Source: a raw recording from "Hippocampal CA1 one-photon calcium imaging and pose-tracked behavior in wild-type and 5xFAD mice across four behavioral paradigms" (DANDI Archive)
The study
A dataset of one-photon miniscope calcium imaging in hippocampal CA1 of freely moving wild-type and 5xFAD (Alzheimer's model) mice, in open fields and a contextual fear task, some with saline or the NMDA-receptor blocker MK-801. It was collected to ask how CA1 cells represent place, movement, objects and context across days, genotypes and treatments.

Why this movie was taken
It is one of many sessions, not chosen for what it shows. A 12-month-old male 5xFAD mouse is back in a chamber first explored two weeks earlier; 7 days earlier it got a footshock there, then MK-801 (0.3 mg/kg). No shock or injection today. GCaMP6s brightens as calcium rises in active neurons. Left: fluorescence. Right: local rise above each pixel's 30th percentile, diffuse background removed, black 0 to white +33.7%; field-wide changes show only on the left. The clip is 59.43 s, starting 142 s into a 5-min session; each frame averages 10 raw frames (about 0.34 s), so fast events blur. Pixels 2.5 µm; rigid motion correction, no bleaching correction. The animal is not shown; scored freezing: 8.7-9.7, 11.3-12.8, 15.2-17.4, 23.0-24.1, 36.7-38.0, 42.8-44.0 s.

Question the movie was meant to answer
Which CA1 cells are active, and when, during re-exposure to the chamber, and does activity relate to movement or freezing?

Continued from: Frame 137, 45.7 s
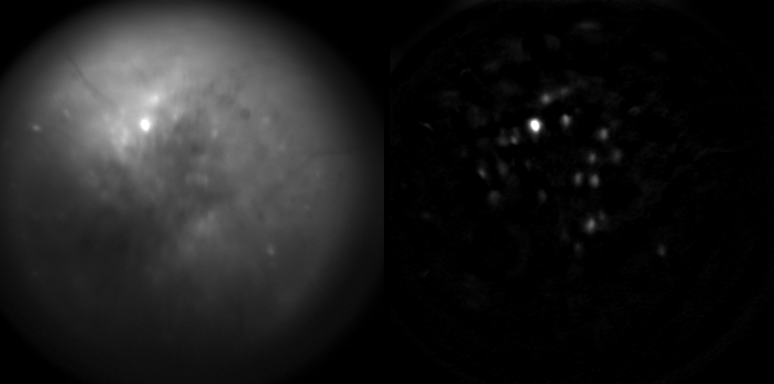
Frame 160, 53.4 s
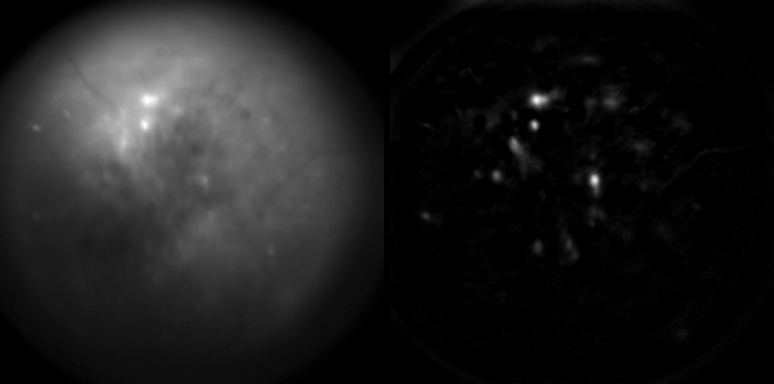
CA1 activity passes between close neighbours while the exceptional burst cell keeps declining. In the pair at the dark area, the cell that led at 10.4 s strengthens by 47.0 s and then fades. Its partner dims, then becomes very bright by 49.4 s. A body touching the partner's lower side joins by 50.4 s, but only the partner re-brightens, at 52.4 s. Such alternation suggests separate bursts from inputs that are only partly shared, and neither cell always leads.

Just above the exceptional cell, a weak elongated signal jumps to very bright between 48.3 and 49.4 s, in raw fluorescence too. Two lobes are visible, and by 53.4 s one dominates, so two overlapping cells fit best.

The exceptional cell's light has been falling since about 42 s, halving in roughly 4 s, but only now leaves display maximum. Its long elevation therefore reflects two stacked bursts and an ordinary slow decay more than steady firing. In other work, CA1 pyramidal cells in slices from young 5xFAD mice are hyperactive with weakened inhibition [PMC8204558], but one cell cannot show that here.

Two somata farther below appear between 51 and 52 s. A streak emerges by 53.4 s with its head where the first bright soma of the clip fired, so that cell may be active again with its dendrite or an overlapping neighbour. No freezing is scored throughout.

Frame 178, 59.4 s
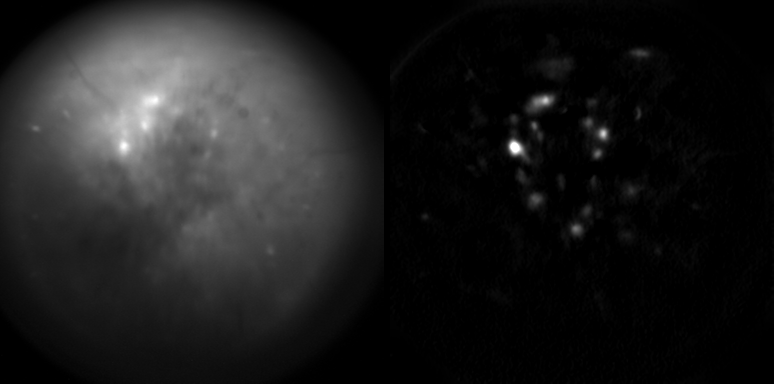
CA1 passes activity around the border of the dark area, then produces another strong burst. Cells on the far flank join one by one: two by 54.4 s, the long-bright cell of the first 10 s by 55.4 s and another below it by 57.1 s, while the partner that re-brightened earlier steadily fades. Two cells inside the border peak near 57.4 s and decline within a second, suggesting brief firing; one of them is the third member of the cluster that lit at 12.1 and 42.0 s.

The soma at the head of the streak, dim at 57.8 s, is very bright at 58.1 s, reaches display maximum by 58.4 s and stands out in raw fluorescence, as expected from an intense burst. Its centre matches the first bright soma of the clip and lies about 20 µm from the streak body that burst at 26 s, so it is probably the early cell firing again. A tail brightens with it and weakens by 59.4 s. This co-activation favours a dendrite, although nearby spots active at 56-57 s leave overlapping cells possible. Above the exceptional cell, dominance moves from one lobe to the other, supporting two cells.

No freezing is scored here. Across the clip, recruitment continues inside and outside freezing without a clear freezing-specific set. The widest recruitments came while recorded body motion was high, but motion is also high at times in these last seconds without one, so the link is weak.

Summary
CA1 pyramidal cells fire sparsely, in bursts, under shared excitation and local inhibition. GCaMP6s reports each burst as a steep rise and a decay lasting seconds. Over this minute, a small active set kept turning over instead of staying fixed. About a dozen cells were active at 0 s, and local and wider recruitments followed at 2.0-3.4 s. One member of the early group of three burst at 3-4 s and decayed over about 10 s. Cells took turns until a wider recruitment at 22-27 s, when several somata, including the body at the streak, burst strongly. Further staggered sets followed at 30-32 s. From 34.2 s one soma produced an exceptional burst, fired a second and slightly larger one at 38.3-40.3 s, and declined from about 42 s. Neighbours alternated from 40 to 57 s, and another burst followed at 58.1-58.4 s. Many of these were the same cells used again: the early long-bright cell at 41, 55 and 59 s, the first bright soma at 54 and 58 s, and a tight pair at 10-11, 14-18, 41-45 and 47-54 s.

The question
The movie answers this partly. It shows clearly which visible sites were active and roughly when: the early long-bright cell (0-15, 41-45, 55-57, 59 s), the first bright soma (1-9, 54, 58-59 s), the streak body next to it (26-35 s), the exceptional cell (34-58 s) and many briefer cells. Overlap and haze leave some identities uncertain. For freezing, I saw no consistent set. Recruitment began before bouts (8.1-8.4 s, 14.1 s), during them (9.1 s, 16.8 s, 43.3 s) and far from them (25.5-27.5 s, 58.1 s), and long events ran across bouts. Onsets were only slightly rarer during freezing (about 2.0 against 2.5 per second, no more than shifted timings give by chance). Six bouts totalling about 8 s, with a slow indicator, cannot exclude a modest relation. For movement, the recorded body-motion index (2-s means) can be compared with activity. Mean local signal tended to be higher with more motion (r about 0.4), chiefly because the broad recruitments at 0-4, 24-28 and 30-36 s came in active periods. One in ten time-shifted comparisons did as well, motion at 46-58 s brought no such wave, and clips from four other mice gave relations of either sign. So a movement relation is suggested but not established, and position is not shown.

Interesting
1. One soma stayed at display maximum from about 35 to 51 s and elevated until about 58 s. Light around it shows two bursts (34.6-35.6 and 38.3-40.3 s) and then a decay with a half-time of roughly 4 s, close to that of other bursting cells here. Repeated firing, perhaps place-related, is therefore more likely than poor calcium clearance; amyloid-related hyperactivity cannot be judged from one cell. I am confident of the two bursts, not of their cause. Unbinned traces aligned to position, wild-type comparisons and plaque staining would test it.

2. Adjacent cells alternated, and one tight pair was used several times with changing order: one cell led at 10.4 and 46.7 s, the other at 14.1, 40.6 and 49 s. A third neighbour lit only briefly, at 12.1, 42.0 and 57.4 s. These cells may share part of their input, such as place, but not a fixed sequence. I am fairly sure, since the tissue did not drift and the raw signal agrees, though light mixing could distort small lags. Source-separated traces tested against shuffled timing, or two-photon imaging, would check this.

3. Active cells repeatedly bordered a dark central area (22-27.5 s, 59.4 s). Onsets were rarest at its core and densest about 100 µm from its centre, but several strong, recurring cells, including the pair, lay inside the border. It could reflect vessel shadow, tissue curvature, weak expression or, speculatively, local pathology; baseline fluorescence is also lower there, so weaker detection may add to it. I am fairly sure of the pattern and unsure of its cause. Focal stacks and histology for vessels, GCaMP and plaques would separate these.

